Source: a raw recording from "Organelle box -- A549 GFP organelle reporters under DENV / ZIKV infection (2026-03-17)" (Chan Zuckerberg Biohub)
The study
Live human A549 lung adenocarcinoma cells, each well carrying one GFP-tagged marker (NPM1, H2BC21, ACTB, SLC3A2 or G3BP1), were imaged in 3D every 6 h on a spinning-disk confocal in two uninfected wells, one dengue-infected well and one Zika-infected well. The collection allows organelle markers to be compared across conditions; nobody chose this field for what it shows.

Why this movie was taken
It is one uninfected control field, from well B5; well A5 is the other control. Left panel: GFP-tagged G3BP1, a stress granule marker, as the archive's maximum projection, which may not span the cells' whole depth; reduced in size, gamma 0.7, fixed contrast, and the brightest parts can saturate. Right panel: label-free phase of the same field, one plane only, reconstructed from brightfield. Both are grey. Scale 0.353 µm per pixel. Only 5 frames, at 0, 6, 12, 18 and 24 h after the first, so cells can move, divide or detach unseen between them. No correction for bleaching, drift or focus was added. Fields of one well may overlap.

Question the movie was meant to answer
Without virus, how is G3BP1 distributed in the cells, and do its distribution, the cells' shape or their number change over 24 h?

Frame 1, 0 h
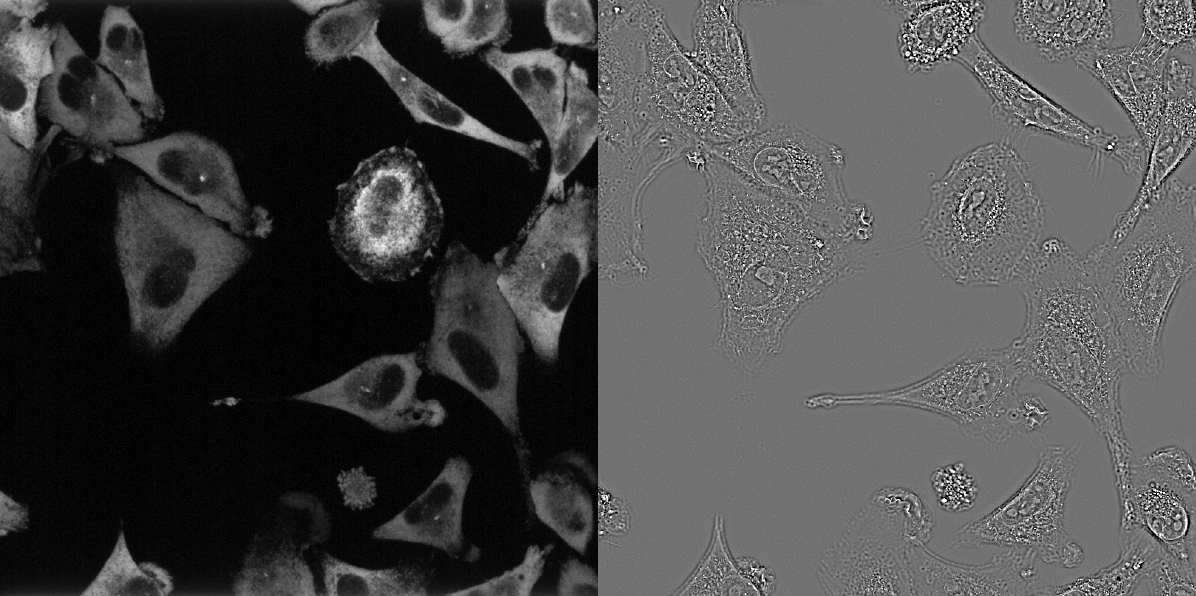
These A549 cells, an epithelial line from lung adenocarcinoma, carry GFP-tagged G3BP1, a cytosolic RNA-binding protein. In other work, when stress blocks translation initiation, mRNAs leave polysomes and G3BP1 binds them, driving condensation into stress granules; in unstressed cells it stays dispersed. Flaviviruses such as dengue and Zika are known to interfere with this response, so this uninfected well gives the baseline: does G3BP1 stay dispersed while the cells simply grow and move for a day?

At the start, most cells look unstressed. G3BP1 fills the cytoplasm fairly evenly and is largely kept out of the nuclei, which stand out as dark ovals. A few cells have one or two small bright foci near the nucleus, too few to resemble a full stress-granule response, and their identity is uncertain. One broadly spread, disc-shaped cell differs, with a bright, mottled G3BP1 signal around its nucleus; higher expression, greater thickness or real clustering could each explain it.

The cells are sparse and mostly well attached, many elongated or triangular. One has a long, thin process ending in a G3BP1-containing tip, probably a trailing tail. A small, rounded, knobbly body nearby is probably a dying cell or a fragment.

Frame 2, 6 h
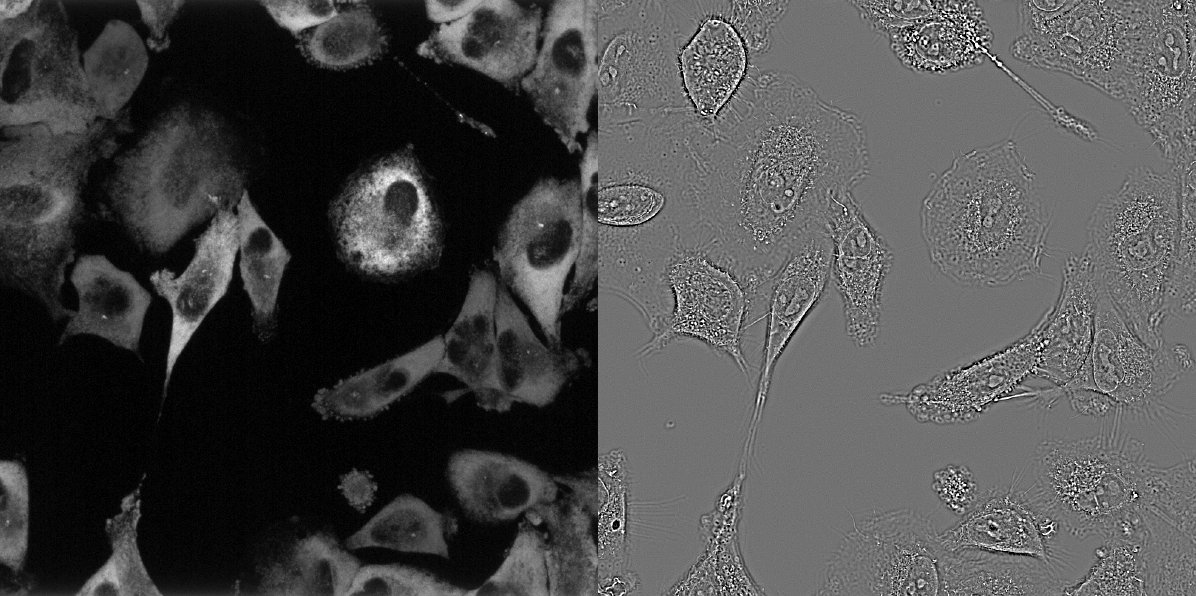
The G3BP1 pool stays largely dispersed while the cells keep crawling and reshaping, so this control shows no sign of a spreading stress response. Several cells carry one small focus or a close pair beside the nucleus, as some did at 0 h. That regular placement could reflect a centrosome-associated pool or an autofluorescent body; numerous granules scattered through the cytoplasm would be expected of a stress response.

One cell at the upper left is probably in mitosis. G3BP1 spreads through it without a clear nuclear void, leaving only an irregular, faintly darker patch, as expected if the nuclear envelope has opened and condensed chromosomes exclude the protein. Phase shows no nuclear outline, and fine fibres around its sharp edge, probably retraction fibres. So division does contribute new cells here.

The disc-shaped cell has barely moved and keeps its bright, mottled perinuclear G3BP1. Its persistence makes a brief stress episode less likely, but does not settle the cause.

Where a large triangular cell and its neighbour lay, one broad, faint cell and three smaller ones now sit, through migration, division or both. One of these is joined by a long, thin thread, tens of micrometres long, to a cell at the bottom edge, and a cell near the top trails a similar process where an elongated cell lay before. Such tails fit crawling with slow rear retraction. The knobbly body remains unchanged.

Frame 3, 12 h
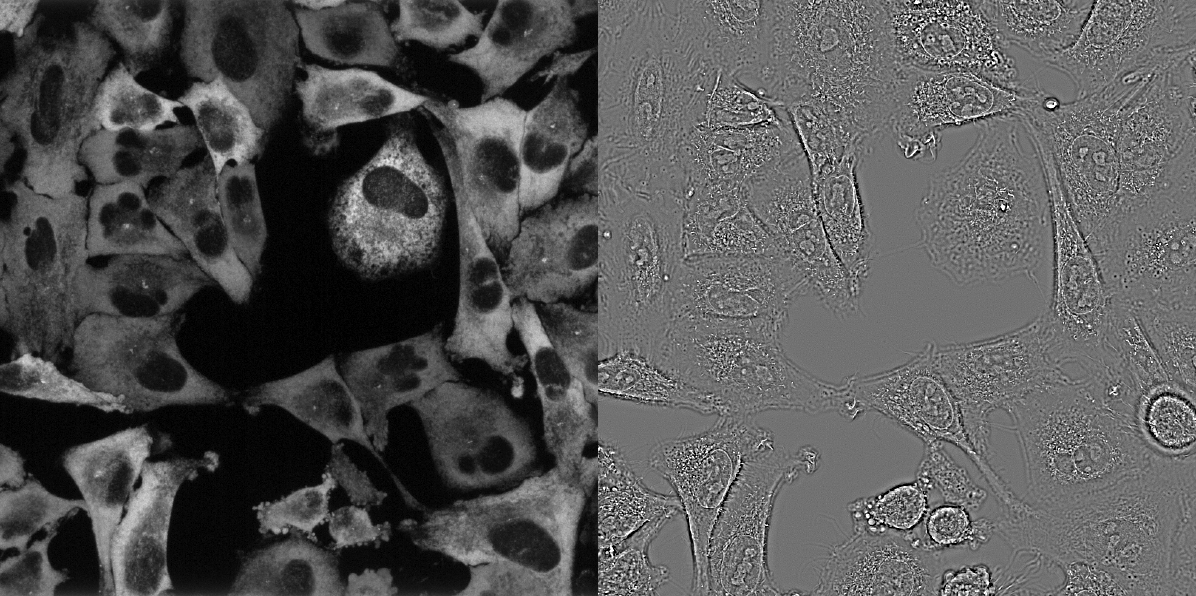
The sheet is filling in while G3BP1 stays mostly dispersed. The field holds roughly 41 cells, counting those cut by its edges, against about 28 at 6 h, packed edge to edge on the left and upper right. A549 cells usually take about a day to double (23.6 h in PMC7781920), so division alone is unlikely to explain this; crawling in from outside probably contributed. The disc-shaped cell stays in place, which argues against a large shift of the field.

That cell is now pear-shaped, and its nucleus is no longer veiled by bright cytoplasm, as if the cell body had flattened. Its G3BP1 is spread more evenly and peppered with small dark gaps, so the mottling looks more like vesicles or other organelles excluding cytosolic G3BP1 than like stress granules.

Several cells have lobed or paired nuclei, as a few did at 0 h, including one to its right with cytoplasm between the two halves. These could be binucleate or deeply folded. At the lower centre, two adjoining rounded cells are blebbing; they could be daughters finishing division or dying cells, and a single time point cannot say which. A smooth round cell in phase at the right edge has no matching round G3BP1 outline, so it probably sits above the imaged depth, dividing or detaching.

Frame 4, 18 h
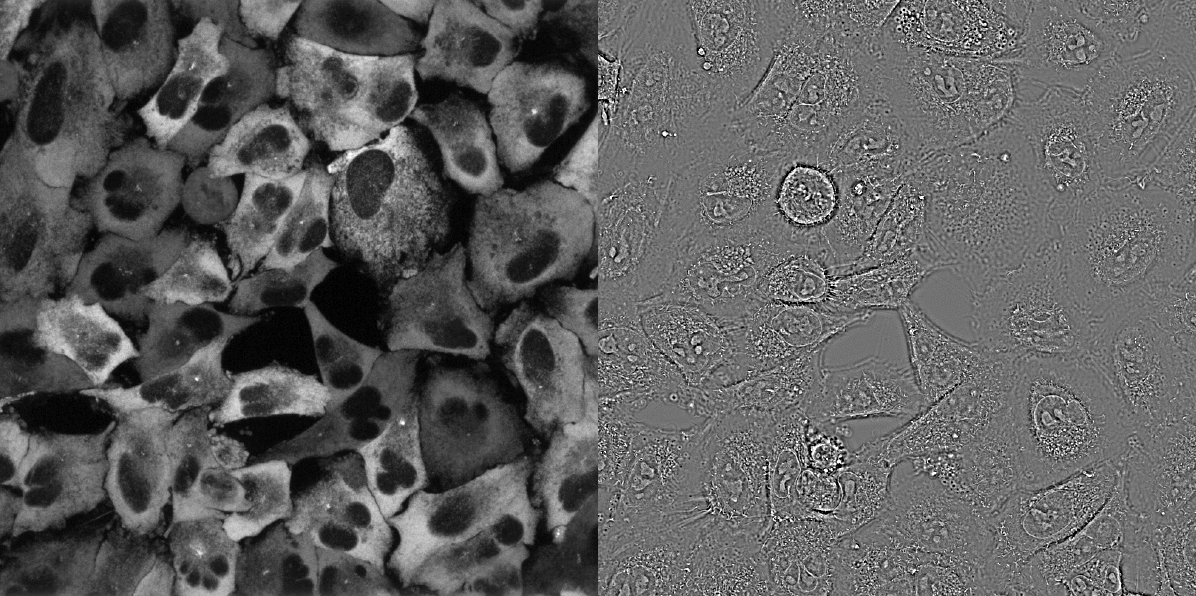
The cells have nearly closed the sheet, and crowding has not driven G3BP1 into granules. The field now holds roughly 59 cells, and the broad open spaces have shrunk to a few small gaps, whose smooth, concave edges suggest that stretched cells hold them under tension. Spreading, crawling inward and division probably all contributed. G3BP1 remains dispersed, with only the familiar one or few foci beside some nuclei.

The formerly isolated disc-shaped cell now has neighbours against it, yet keeps its mottled cytoplasm and dark nucleus.

Left of it, a cell that is round in phase has faint G3BP1 throughout, broken only by an irregular, slightly darker patch instead of a smooth nuclear void. It is probably mitotic: nuclear-envelope breakdown would let G3BP1 mix throughout the cell, and condensed chromosomes would exclude it from the patch.

Spread cells now occupy the site of the blebby pair, with one small knobbly body among them. Daughters that bleb and then re-spread after division would look like this, but so would neighbours moving in over dying cells. A nearby cell, probably the same as at 12 h, keeps its several nuclear lobes, suggesting a lasting abnormality.

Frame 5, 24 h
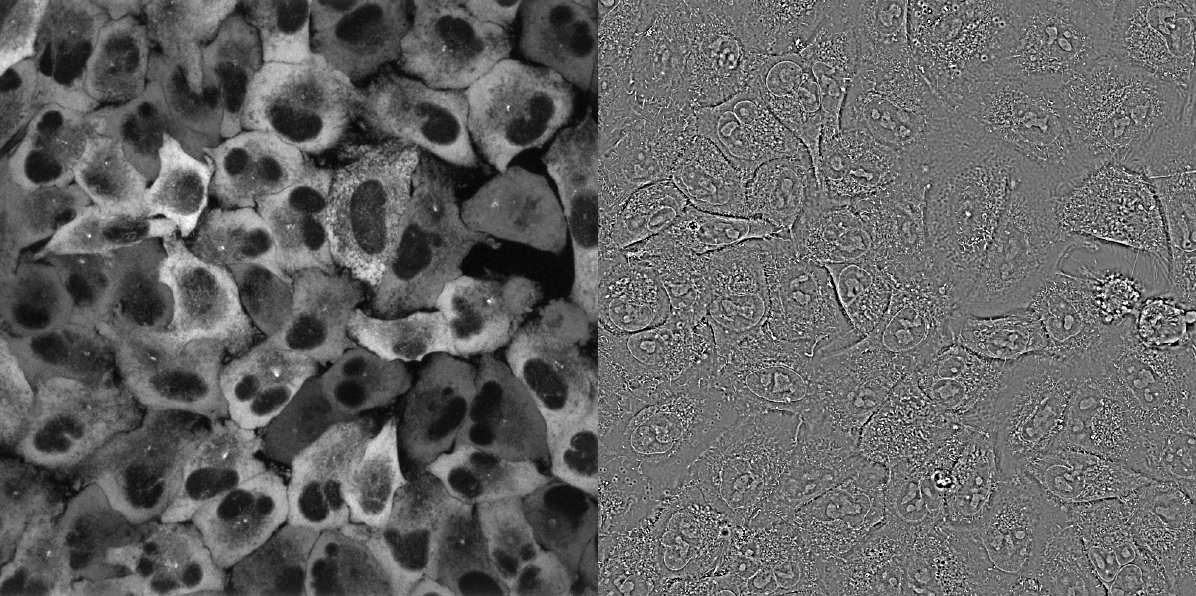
The cells have turned an almost closed sheet into a nearly continuous one, and G3BP1 is still dispersed in the cytoplasm. The central gaps are gone, filled by spreading, crowding and probably new daughters, and the field holds roughly 67 cells against 25 at the start.

The round mitotic candidate of 18 h is no longer rounded, and its daughters cannot be picked out. Another probable mitotic cell has appeared at the right: G3BP1 fills it evenly except for an irregular dark patch, with no nuclear void and no nuclear outline in phase, although it is still polygonal. It borders a new gap crossed by fine fibres, which suits a cell drawing in its edge and leaving retraction fibres. Across the gap lie two adjoining blebby, rounded cells; late division or death could explain them.

Small foci still sit singly or in tight clusters near nuclei, several in the notch between paired nuclei or lobes. That favours a centrosome-associated or other perinuclear body over stress granules. In the polygonal mitotic candidate, however, the brightest cluster lies about 12 µm to one side of the dark patch, with no equally bright partner opposite as two spindle poles would predict, so a simple centrosome label is doubtful.

The mottled cell has narrowed beside a neighbour, its nucleus now elongated, but its texture persists. Over 24 h, cell number and packing changed clearly; G3BP1 distribution did not.

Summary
G3BP1 is a cytosolic RNA-binding protein that, in other work, condenses with stalled mRNAs into stress granules when translation initiation is blocked. In these uninfected A549 cells it stayed dispersed and mostly outside the nuclei while the population changed around it. At 0 and 6 h, sparse cells spread, reshaped and trailed long processes, consistent with crawling. By 12 h many more cells occupied the field, by 18 h only small gaps remained, and by 24 h the sheet was nearly continuous apart from a new gap at the right. Rough counts, partial cells included, ran 25, 28, 41, 59 and 67. That exceeds one doubling, about a day in this line (23.6 h in PMC7781920), so inward crawling probably added to division. Probable mitotic cells appeared at 6, 18 and 24 h, with G3BP1 spread through the cell around an irregular dark patch, as expected once the nuclear envelope breaks down; no division was followed from start to finish. A few blebby cells were either dying or dividing. One persistently mottled cell stayed put as neighbours packed against it.

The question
Without virus, G3BP1 is mainly diffuse and cytoplasmic, with one or a few small foci beside some nuclei. All five frames show this, with no visible shift to many cytoplasmic granules. Cell shape and number do change: isolated, often elongated cells at 0 and 6 h become a packed sheet of mostly compact, polygonal cells at 18 and 24 h.

The movie answers clearly for the sampled times, but only partly for the whole day. Many bright granules are plain in some cells of the dengue and Zika fields examined at 24 h, imaged the same way, so a response of that size would have shown here. Stress granules can form within minutes and largely clear within hours in A549 cells (PMC12978184), so brief episodes could be missed; one cell in the other control well is full of granules at 18 h, so uninfected cells are not always free of them. Projection could still hide very small granules, and one field cannot represent the well or separate division from migration.

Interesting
Many cells have lobed or paired nuclei, a few already at 0 h and more conspicuously from 12 h; the other control fields have them too. Failed cytokinesis or nuclear folding could explain them, as could effects of the tag or imaging, or the line's normal variation. I am confident of the shapes, but not of the cause or of a true rise in frequency. Lamin and membrane staining, compared with untagged, unimaged cells, plus frequent imaging through mitosis, would test this.

Small foci sit beside nuclei, several in the notch between lobes at 24 h. A centrosome-associated pool is possible, with low confidence, and a probable mitotic cell with its brightest foci all on one side weakens it; autofluorescent lysosomes or aggregates are alternatives. Pericentrin and lysosome staining, untagged controls and cycloheximide, which dissolves stress granules, would separate these.

The large mottled cell apparently remained undivided for 24 h, its G3BP1 interrupted by small dark gaps. Vesicle-rich cytoplasm, perhaps in a senescent cell, is a guess with low confidence; lysosome and lipid dyes, p21 and senescence-associated β-galactosidase would test it.

